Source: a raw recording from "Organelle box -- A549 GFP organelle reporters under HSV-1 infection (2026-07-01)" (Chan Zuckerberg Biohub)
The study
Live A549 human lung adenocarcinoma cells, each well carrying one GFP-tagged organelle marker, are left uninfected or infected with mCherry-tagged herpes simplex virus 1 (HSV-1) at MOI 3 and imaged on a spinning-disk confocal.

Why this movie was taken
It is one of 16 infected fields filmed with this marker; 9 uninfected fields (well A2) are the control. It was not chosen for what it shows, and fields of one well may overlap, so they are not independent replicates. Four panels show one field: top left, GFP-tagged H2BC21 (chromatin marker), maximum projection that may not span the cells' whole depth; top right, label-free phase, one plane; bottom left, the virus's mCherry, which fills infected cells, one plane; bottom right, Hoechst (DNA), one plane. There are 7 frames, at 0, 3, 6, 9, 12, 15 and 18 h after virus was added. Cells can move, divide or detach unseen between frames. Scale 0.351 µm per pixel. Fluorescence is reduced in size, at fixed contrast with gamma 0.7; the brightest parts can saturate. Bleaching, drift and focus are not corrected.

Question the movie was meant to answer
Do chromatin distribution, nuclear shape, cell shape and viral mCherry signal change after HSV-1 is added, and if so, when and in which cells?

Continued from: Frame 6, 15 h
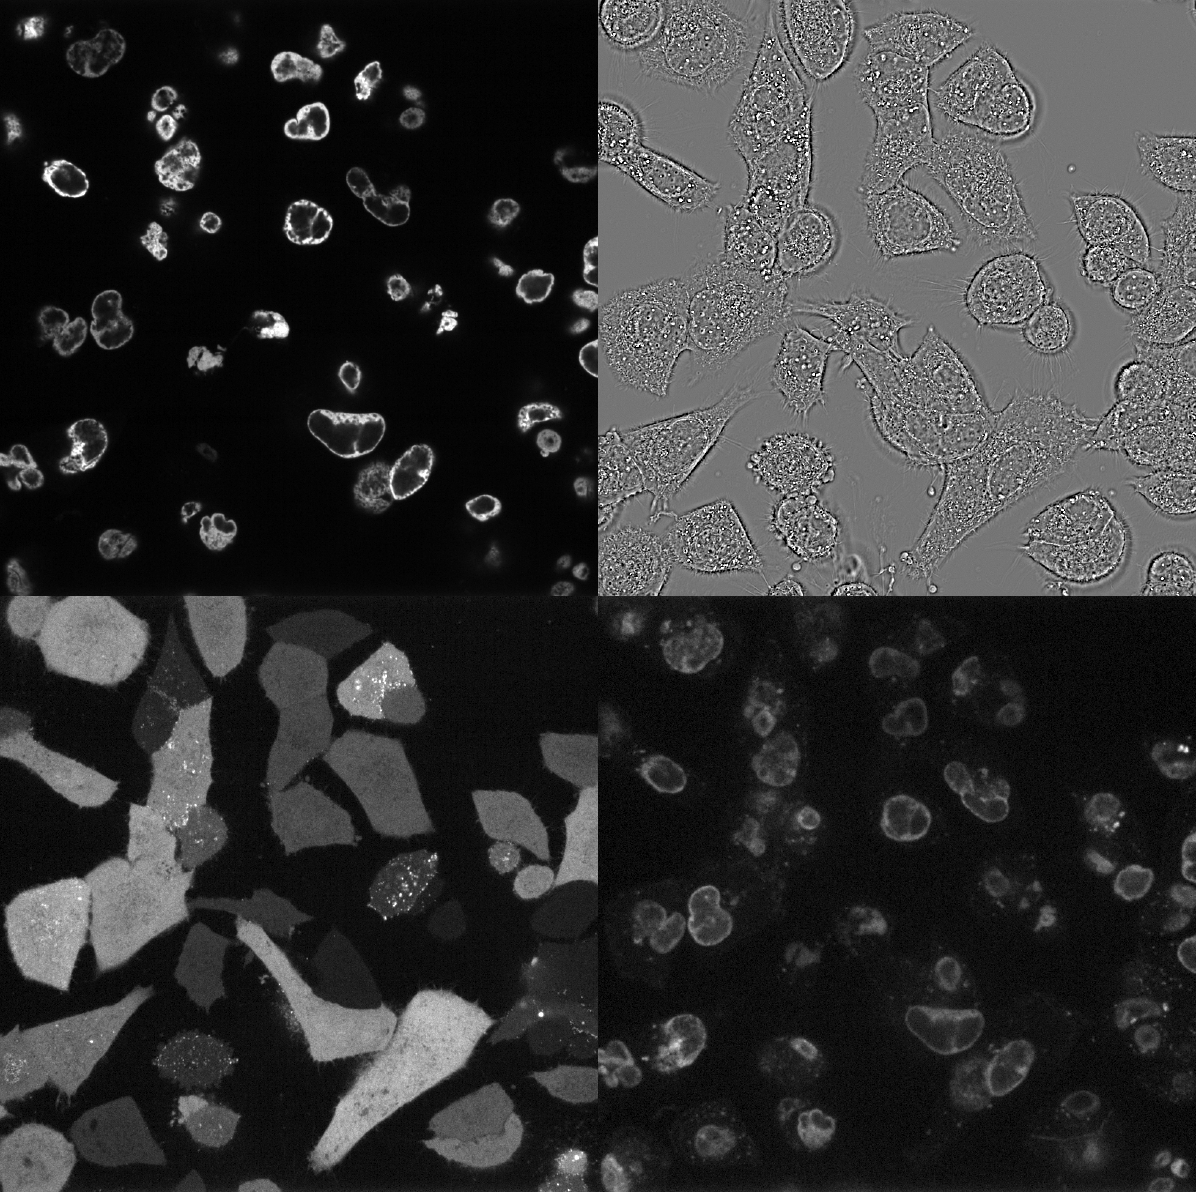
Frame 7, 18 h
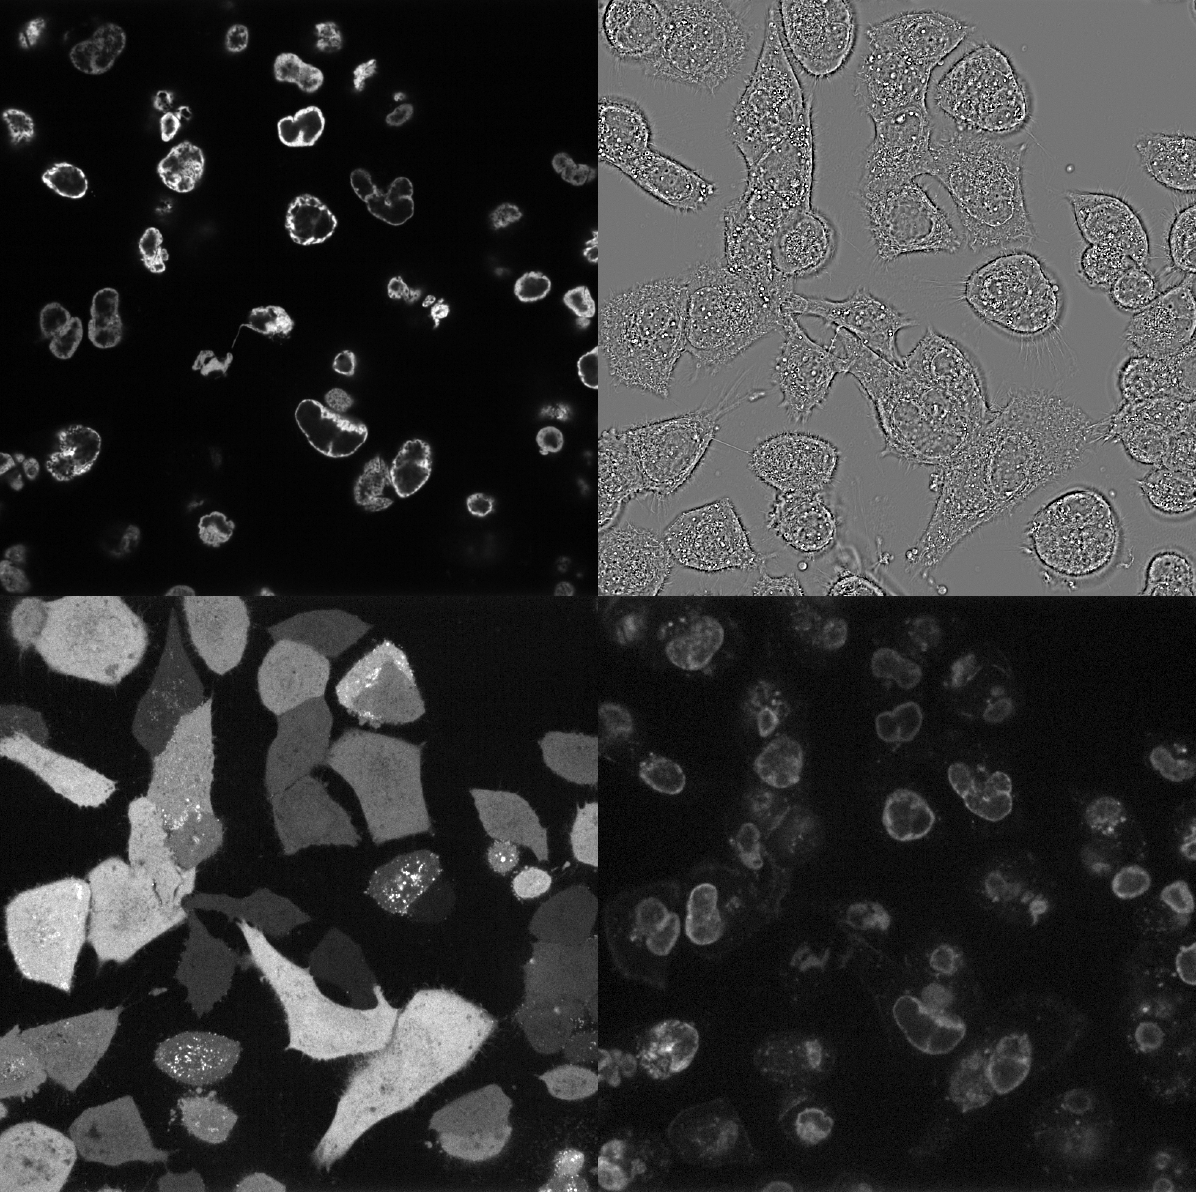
Infection is consolidating, with no new recruitment needed: nearly every nucleus already lay in a positive cell. Most bright cells gain modestly, up to about 40%, while in the upper central column the second cell more than doubles and the fainter top cell nearly does. The two putative daughters stay as faint as at 12 h, so expression stays very uneven.

The H2BC21 strand between these daughters is now thicker and brighter, and their chromatin is still clumped. This is probably a chromatin bridge, so division most likely occurred but sister DNA failed to separate. Whether virus caused this is unknown.

Margination persists: the large mid-field nucleus has become bean-shaped around its still divided void, with chromatin heaped at the notch, where a neighbouring nucleus now sits and may press on it. The unrimmed member of the touching pair keeps its streaky chromatin, with little change from 15 h.

The lobed, H2BC21-poor cell has lost its blebs and roughly tripled its mCherry, with brighter puncta, so it retains its contents. Its nucleus is still collapsed, however, so whether it is dying remains open. On the right, paired cells have drawn into smooth, rounded bodies; the upper pair's bright member wraps its dimmer partner. Their distinct mCherry levels suggest close packing or overlap, not cytoplasmic fusion.

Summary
HSV-1 delivers its DNA to the nucleus, where viral expression and replication remodel the space that host chromatin occupies. At 0 and 3 h no A549 cell showed mCherry. At 6 h a few were faintly positive, at 9 h about half, by 12 h most, and by 15 h essentially all. Onset was staggered, as in other work where it varied by over 3 h between cells even at MOI 5 (PMC5671993). Brightness rose more modestly from 15 to 18 h, leaving strong and weak expressers side by side.

H2BC21 chromatin began as a mottled fill. By 3 h its large holes had become smaller and rounder. From 6 h some nuclei opened large voids, and between 9 and 15 h many became rims crossed by septa, which persisted in the large mid-field nucleus to 18 h. Hoechst showed the same pattern, so DNA was displaced, not just the tagged histone. Growing replication compartments are the likely cause, although viral DNA was not labelled.

Cells retracted across the field by 6 h, before most were positive. Some later rounded, but many strong expressers stayed spread and attached at 18 h.

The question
Yes: all four change, and the uninfected fields examined show none of these changes. Viral mCherry appears at 6 h and fills most cells by 12 h; three uninfected fields stay dark. Large voids occupy no nuclei at 0 h, about 40% at 9 h and 60–65% from 12 h; in uninfected fields nearly all nuclei stay mottled. The link to reporter brightness is loose at 9 h (9 of 19 positive nuclei, 5 of 17 dim ones), so voids can precede bright mCherry. The typical nuclear outline shrinks from about 215 to 120 µm², but stays near 200 µm² without virus. This is projected area and may reflect cell retraction, not lost volume; lobed nuclei existed at 0 h. Cell cover falls from 84% to about 70%, in positive and dark cells alike, while uninfected sheets spread and gain nuclei. Two other infected fields behave similarly. Each condition is one well, so a well effect is not excluded, and 3 h gaps leave many nuclei untraceable.

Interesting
1. A weakly positive cell rounded around condensed chromatin with stray fragments at 9 h. Two apparent daughters followed, joined by an H2BC21 strand faintly at 15 h and clearly at 18 h. Infection may disrupt sister separation; in other work, HSV-1 ICP0 degrades centromere proteins (PMC3447814). A bridge is likely, but a similar thin strand between nuclei occurs in an uninfected field, so a viral cause is quite uncertain. Film every few minutes, and count bridges per division in both wells.

2. One cell at the left holds two nuclei within a single outline: at 9 h one had hollowed and the other was mottled, and by 12 h both had hollowed. Replication may start independently in each nucleus despite shared cytoplasm. Confidence is moderate, from one cell. A touching mid-field pair differs for longer, but may be overlapping cells. Use a membrane marker, z-stacks and labelled ICP8 or viral DNA.

3. Bright mCherry puncta appear in a few cells at 9 h and multiply, even where diffuse signal is weak; uninfected cells lack them. They could be lysosomes or autophagic vesicles, since mCherry survives acid, or engulfed debris. Their presence is clear, their identity a guess. Test with LAMP1 or LC3 markers and bafilomycin.

